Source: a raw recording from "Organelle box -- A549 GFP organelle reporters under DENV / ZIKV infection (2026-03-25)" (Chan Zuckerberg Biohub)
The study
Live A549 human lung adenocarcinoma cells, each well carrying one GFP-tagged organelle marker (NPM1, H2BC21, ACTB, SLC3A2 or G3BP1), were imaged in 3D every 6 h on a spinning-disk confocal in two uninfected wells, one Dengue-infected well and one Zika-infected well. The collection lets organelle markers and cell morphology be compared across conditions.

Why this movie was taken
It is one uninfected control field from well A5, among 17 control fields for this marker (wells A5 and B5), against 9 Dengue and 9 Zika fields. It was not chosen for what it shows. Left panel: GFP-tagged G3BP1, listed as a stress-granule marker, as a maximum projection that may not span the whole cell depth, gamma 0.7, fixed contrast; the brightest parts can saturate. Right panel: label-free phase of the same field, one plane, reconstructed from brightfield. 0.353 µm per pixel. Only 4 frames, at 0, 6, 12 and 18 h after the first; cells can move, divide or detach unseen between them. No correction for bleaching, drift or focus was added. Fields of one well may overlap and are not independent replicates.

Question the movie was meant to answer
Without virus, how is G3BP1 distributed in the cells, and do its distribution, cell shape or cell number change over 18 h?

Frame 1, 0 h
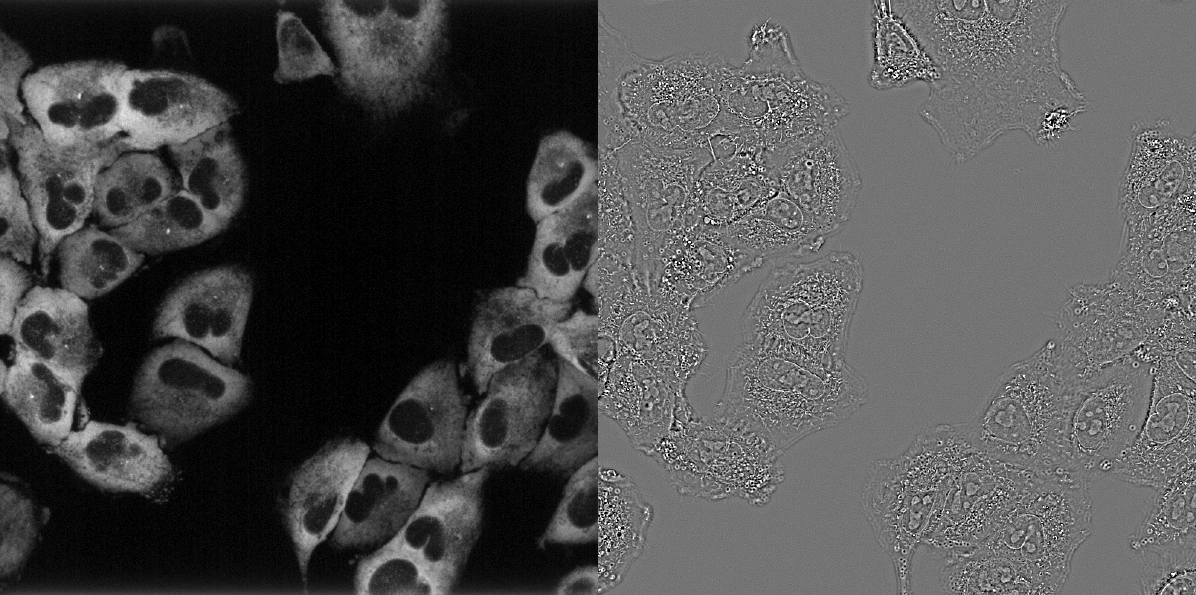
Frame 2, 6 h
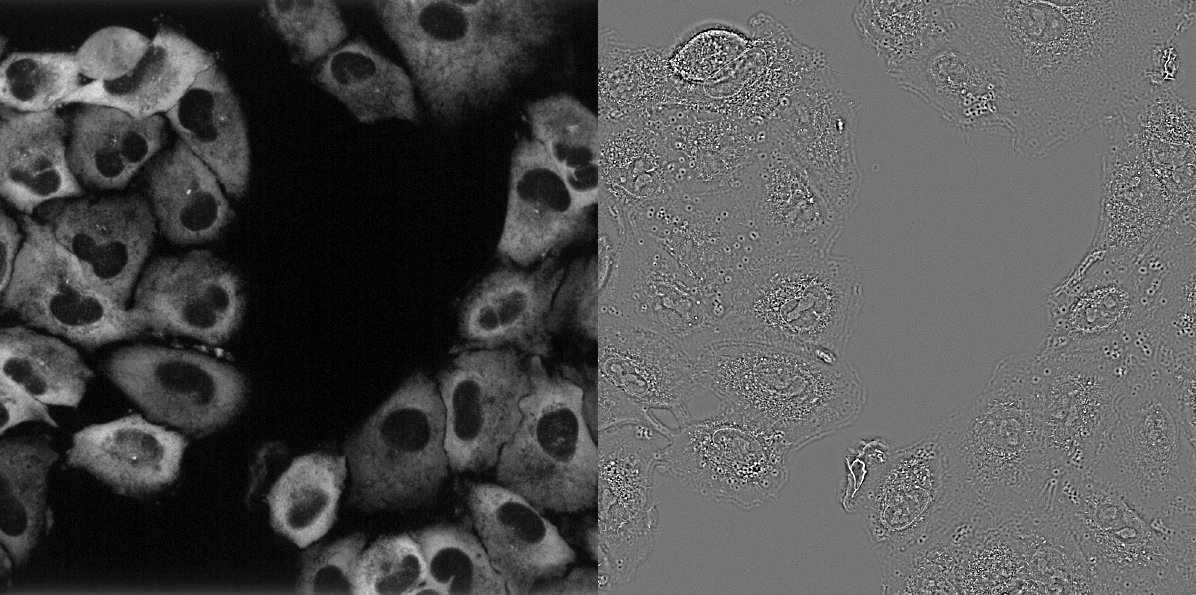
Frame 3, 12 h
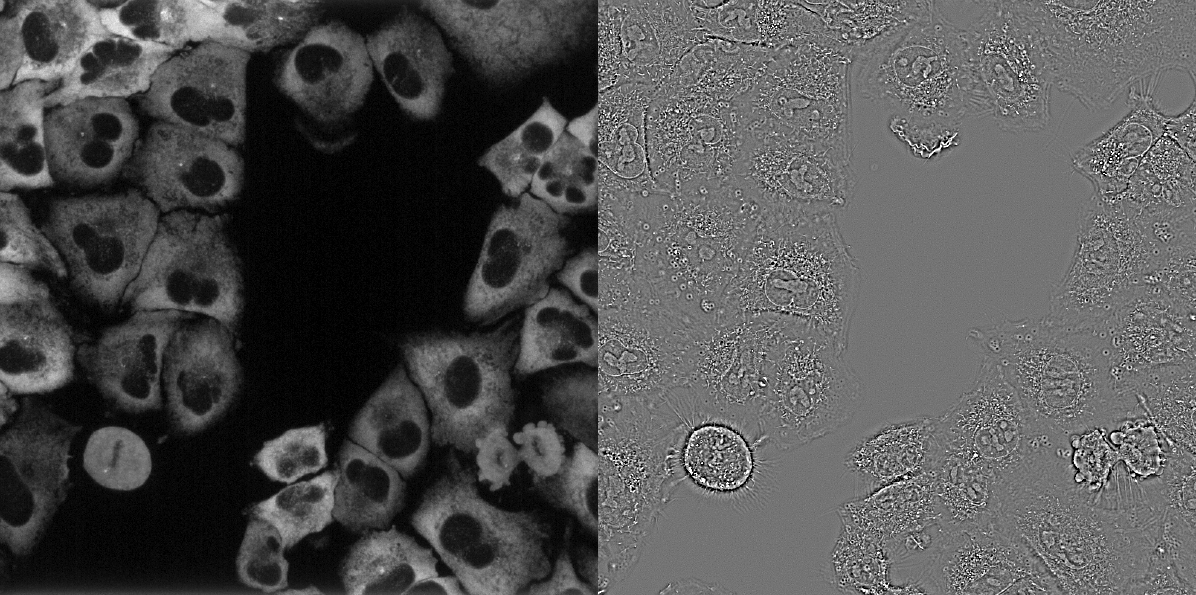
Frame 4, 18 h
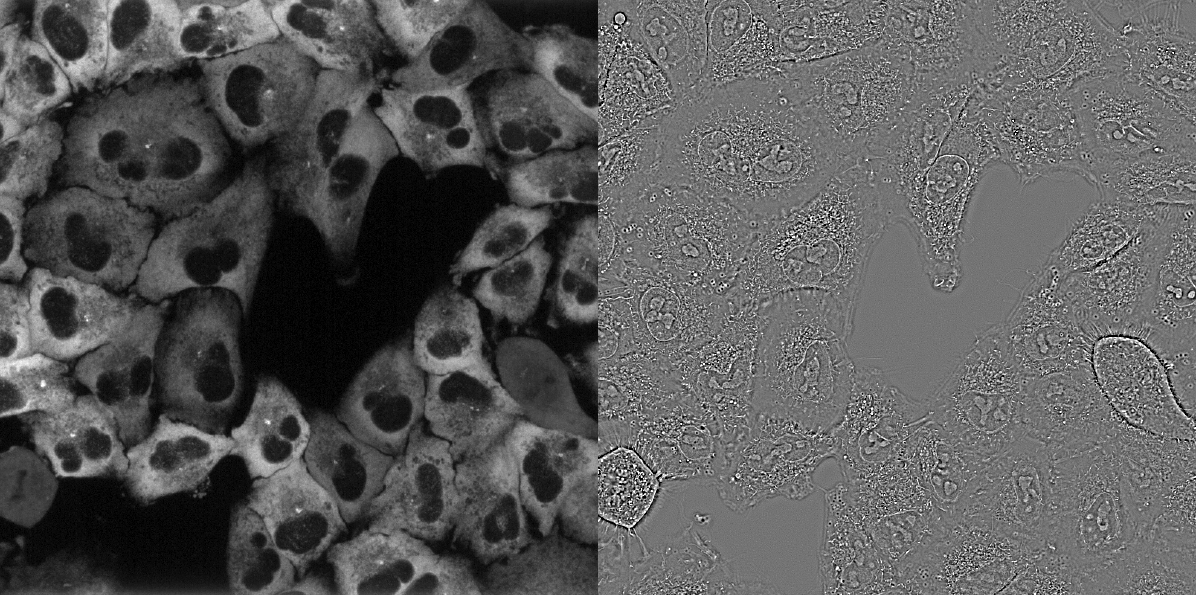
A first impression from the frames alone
Two neighbouring cells may have fused into one multinucleate cell. Frames: at 12 h a cell with a two-lobed nucleus lies beside a cell with one round nucleus. A border separates them and each has its own bright G3BP1 punctum. At 18 h one very large cell fills that place with no visible internal border. It has two dark bodies on one side, a rounder nucleus on the other, and a small punctum group between the nuclei. Inference: the nuclear arrangement, and puncta from both cells gathering in the middle, are what cytoplasmic fusion would give. Failed abscission does not fit as well, because both cells were flat interphase cells at 12 h. An already multinucleate cell moving in, or one cell lying over another, stays possible across the six unseen hours. Spontaneous fusion in an uninfected control would matter if multinucleation were scored as a virus effect.

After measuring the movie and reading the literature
Two control cells may have merged into one
In one uninfected field, two neighbouring lung cancer cells that were separate at 12 h are replaced at 18 h by one large cell outline holding nuclei like both of theirs, which looks like a spontaneous fusion, although the merging itself was not filmed and no membrane marker confirms it.

The tests that would decide this, a membrane section between the nuclei, a DNA marker, two-colour content mixing and denser filming, could not be run. What follows is one event in six movies examined.

At 12 h two A549 cells sit side by side near the gap in an uninfected field. One has a two-lobed nucleus, the other a round one, and each has a G3BP1 punctum. At 6 h a near-black gap crosses the line between them. At 18 h one large cell lies in their place, with two small dark bodies on the first cell's side and a round nucleus on the second's.

Several measurements suit a merger. The two cells total 1694 µm² at 12 h; the single outline covers 2117 µm², a rise of 1.20-1.34 times under jittered outlines, against 0.99, 1.12 and 1.22 in three neighbours. GFP rises 1.22 times, against 0.99, 1.17 and 1.16. Nuclear area does not rise, which argues against a failed division. The dark seam crossed by 80% of scan lines at 12 h is absent between the nuclei, while the cell's three measured neighbour borders still show on 73-93% of lines.

Other measurements weaken it. Any pair of the five cells measured would give a ratio of 1.00-1.25, so size shows about two cells' worth of material but not whose. Phase granules run continuously between the nuclei (0.80, against 0.28 at 12 h), but two clearly separate neighbours score 0.69-0.76, and a look-alike in another control field scores 1.02 at 12 h and lies apart at 18 h. Pale cells in contact often show no GFP seam. The round nucleus is hazier at 18 h, as overlying cytoplasm would make it. The gathered puncta agree in total signal, but on a handful of pixels.

A maximum projection and one phase plane could produce this picture from two overlapping or tightly pressed cells. The larger footprint speaks against overlap but does not exclude it if both cells spread. I put fusion at about 50%, overlap at 28%, and a late reopening between sister cells at 10%.

No clear repeat was seen by eye in five other movies, so no rate, cause or comparison with virus follows. The record has no paper and does not mention fusion. Spontaneous fusion of cancer cells is already known, and A549 cells become multinucleate under staurosporine. What is left as new is at most one unproven candidate in untreated A549 cells. The archive's z-stack and predicted-membrane channel are the first place to look.

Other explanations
1. Overlap or very tight apposition of two intact cells, about 28%.
For: the uninfected2_2 look-alike; a second binucleate-looking pair in the main field at 18 h has little GFP dip (7% of lines) and continuous granularity (0.88) although phase shows an edge; hazier B-like nucleus.
Against: overlap should shrink the joint footprint, yet it is 1.20-1.34 times the summed area, though both cells could have spread; no crossing edge was seen in phase.
2. Sister cells joined by an unseen bridge that reopened late, about 10%.
For: neighbours since 0 h. Against: spread interphase cells at 0, 6 and 12 h and a near-black gap on the scanned line at 6 h. Ancestry unknown.
3. A and B left and a multinucleate cell moved in, about 7%.
For: six unseen hours; size does not identify the pair. Against: nuclear forms and positions match, and C, D and E kept their places.
4. Division of one cell without cytokinesis while the other left, about 3%.
Against: nuclear area does not rise and a single cell would have to grow about 2.4-fold.
5. Display or focus artefact, about 2%.
Against: neighbouring seams stay sharp in the same frame.

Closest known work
Nearest opened: PMC8582398 (review, passages read). It states that spontaneous cell fusion occurs and cites Miroshnychenko et al. 2021 for spontaneous fusions in cancer cell populations (that paper was not found in a check and not opened). Same kind of event; no A549 case in the passages read.
PMC6199859 (passages read): A549 cells become multinucleate giant cells under staurosporine, with a significant polynucleated fraction in treated but not untreated cultures. Same cell line; differs in being drug-induced and not shown as fusion in the passages read.
PMC11172233 (passages read): low fusion, below 0.1% in one assay, between wild-type breast epithelial cells and two breast cancer lines. Same low basal fusion; differs in cells and in two-colour proof.
PMC9957731 (searched inside; abstract): giant cancer cells by asymmetric mitosis, endoreplication, nuclear fusion and karyokinesis without cytokinesis. Differs: other routes.
PMC3916343 (abstract) and PMC6558479 (abstract), not opened: lung cancer-stem cell hybrids, and CoCl2-induced fusion in colon cancer lines.
Left as new: at most one unproven candidate between two untreated A549 cells.

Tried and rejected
Watershed leaked across cells; hand outlines used, then jittered. A brightest-path bottleneck test was uninformative: paths ran round through neighbours, so A-B at 12 h (0.94) scored no lower than G (0.83), and some end points fell on dark pixels. Line scans replaced it but miss tight borders. Pair-sum matching does not single out A+B. Phase granularity, first read as support, is not specific. The second binucleate-looking pair in the field is probably overlap. Searches for A549 fusion gave no direct match.

